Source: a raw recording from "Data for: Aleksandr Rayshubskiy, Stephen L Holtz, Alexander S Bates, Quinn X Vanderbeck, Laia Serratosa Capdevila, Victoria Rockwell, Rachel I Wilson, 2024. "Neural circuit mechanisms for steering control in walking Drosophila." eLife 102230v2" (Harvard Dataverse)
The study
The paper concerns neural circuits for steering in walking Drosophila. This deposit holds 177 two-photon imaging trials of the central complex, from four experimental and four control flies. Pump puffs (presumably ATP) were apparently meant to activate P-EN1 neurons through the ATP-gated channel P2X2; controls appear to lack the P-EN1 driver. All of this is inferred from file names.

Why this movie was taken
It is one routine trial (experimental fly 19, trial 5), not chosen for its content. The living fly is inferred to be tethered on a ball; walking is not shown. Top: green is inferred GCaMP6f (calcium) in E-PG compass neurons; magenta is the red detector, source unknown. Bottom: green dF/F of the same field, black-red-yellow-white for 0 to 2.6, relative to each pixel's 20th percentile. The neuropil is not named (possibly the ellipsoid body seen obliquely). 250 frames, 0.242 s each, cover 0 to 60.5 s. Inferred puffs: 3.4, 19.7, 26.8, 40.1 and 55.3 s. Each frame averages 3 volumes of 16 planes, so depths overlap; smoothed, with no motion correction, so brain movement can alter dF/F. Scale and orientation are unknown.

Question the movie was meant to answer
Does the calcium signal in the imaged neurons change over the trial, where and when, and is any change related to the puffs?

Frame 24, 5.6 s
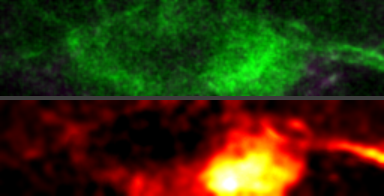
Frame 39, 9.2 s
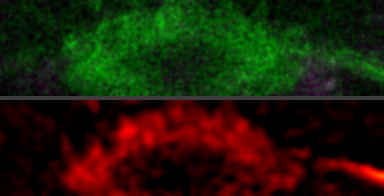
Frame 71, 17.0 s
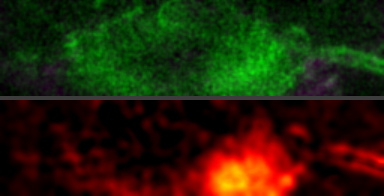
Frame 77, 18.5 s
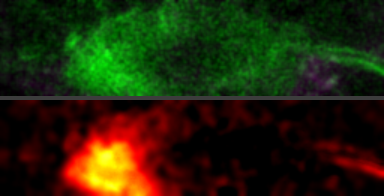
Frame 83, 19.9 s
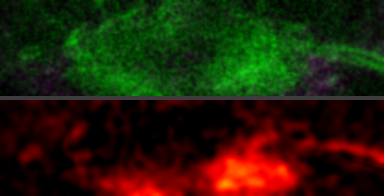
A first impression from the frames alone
Every inferred puff is followed by strong E-PG calcium in the same sector. Frames and notes: strong activity appears in this sector at 5.6, 20.7, 27.5, 41.1-41.3 and 56.9 s, each within about 2.2 s of an inferred puff. It is strongest at 20.7 and 41.3 s. At 41.1 s it follows a state in which the ring was nearly quiet, so an existing bump simply being carried round is a poor explanation. Unprompted visits to the sector (13.6, 32.8, 46.7 s) are mostly weaker, but 60.5 s is also strong. Inference: ATP-driven P-EN1 neurons probably recruit a particular group of E-PG wedges. Puff times and substance are inferred, and a startle turn could look similar.

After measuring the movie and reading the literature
Each puff sends compass activity to one place
In all four usable recordings of one experimental fly, each of 18 logged puffs, meant to excite turn-signalling neurons, was followed within about two seconds by compass-neuron activity in the same part of the ring, an effect the authors already describe and used in their experiment.

What cannot be tested comes first: walking is not shown, the puff contents and site are not in this record, only one experimental fly could be opened, and the no-puff trial is a failed scan. Timing and place are therefore seen; cause is inferred.

The fly's compass is a ring of E-PG neurons in which a patch of activity, the bump, marks heading. P-EN1 neurons push it round when the fly turns. In this fly P-EN1 neurons should carry an ATP-gated channel.

In the main trial 5 of 5 puffs were followed by a strong rise in the lower-right sector, peaking at dF/F 2.15-3.38; other visits reached 1.14-1.73. Circular shifts gave 1.21 on average against 2.64 (p = 0.016). Because puffs were hand-timed, I also compared unpuffed moments with the bump in a similar place: none reached the weakest puffed response. Three more trials of this fly bring the count to 18 of 18 puffs (pooled p = 0.0002). The top and left of the ring do not rise in the main trial.

Some results cut the other way. In trial 16 the weakest puffed peak (1.58) is below two unpuffed ones, and 13.5% of matched frames equal it. Before 2 of the 18 puffs the dim maximum was already in the sector. In the one control movie 3 of 7 puffs precede a peak, one already under way, but there is no excess over shifts (p = 0.32), and a response of 0.3 dF/F would have been detected. Red rises slightly with green. Before 41.1 s the ring was dim, not silent, and activity passed through the bottom wedges, so the reader's argument against a moving bump fails.

Averaging three 16-plane volumes blurs depth and onset, but cannot lock activity to pulses; the rise survives without registration.

Best explanation, about 93% for this fly: ATP at one site in the protocerebral bridge excites the same P-EN1 cells each time and pulls the bump to one ring location. A startle turn is the main rival.

The source paper, PMC12279373, already states that in a given experiment the bump tended to jump to the same location in every trial, and that this was exploited by timing puffs; jumps are rare without the driver. What remains is a small amplitude measurement. The finding is real, explained and known, so interest is low.

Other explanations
1. Startle or self-motion turn. For: walking unseen, and the bump passes intermediate wedges. Against: different starting places end in one sector; no puff-locked excess in the one control; the paper puts compensatory turns usually 1.0-1.5 s after the jump. About 4%.

2. Experimenter timing. The paper says puffs were manually timed to maximise the jump, so shift nulls are not fully fair. Against: in 3 of 4 trials no state-matched frame reaches the weakest puffed peak; in trial 16, 13.5% do. Inflates the size; as sole cause about 2%.

3. Movement, dye or display. Against: robust without registration, uncorrelated with shift, red change much smaller than green. Averaging 3 volumes of 16 planes blurs depth and onset by about 0.24 s and could blend neighbouring wedges, but cannot lock activity to pulses. Under 1%.

4. P2X2 in DNa02. The paper says these cells also carry it but were not depolarised during the jump and the bolus stayed in the bridge. Under 1%.

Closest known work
Nearest opened: PMC12279373, same preparation and data; reports the puff-evoked jump, the same landing location in every trial of an experiment, and the driverless control. Left as new: only a measurement of amplitude at landing against spontaneous visits, in four trials of one fly.

PMC5440168, Turner-Evans 2017 (opened at search passages): activates P-ENs with CsChrimson while imaging E-PGs in the gall in dissected brains; same functional link, no ATP and no fixed ring location in the passages read.

PMC10881393 (opened at search passages): stimulates FC2 in the fan-shaped body, a different cell type and a goal signal rather than a compass jump.

Green et al. 2019 is cited by the source paper as earlier evidence that P-EN1 stimulation makes the bump jump; searches did not return it, so it was not opened.

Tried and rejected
First registration script failed on a software argument and was rerun. Trial 11 could not serve as a no-puff control because the scan failed. Full-circle bump position was not computed since the bottom of the ring is out of the field; in trials 16, 28 and the control only one or two lower-right wedges near the frame edge are measurable. Red bleed-through, movement, saturation and registration were tested and do not explain the rise. Added on re-check: every wedge against every circular shift, unregistered peaks in all trials, and an injected-response test of the control. Searches for Green 2017 and 2019 did not find those papers.

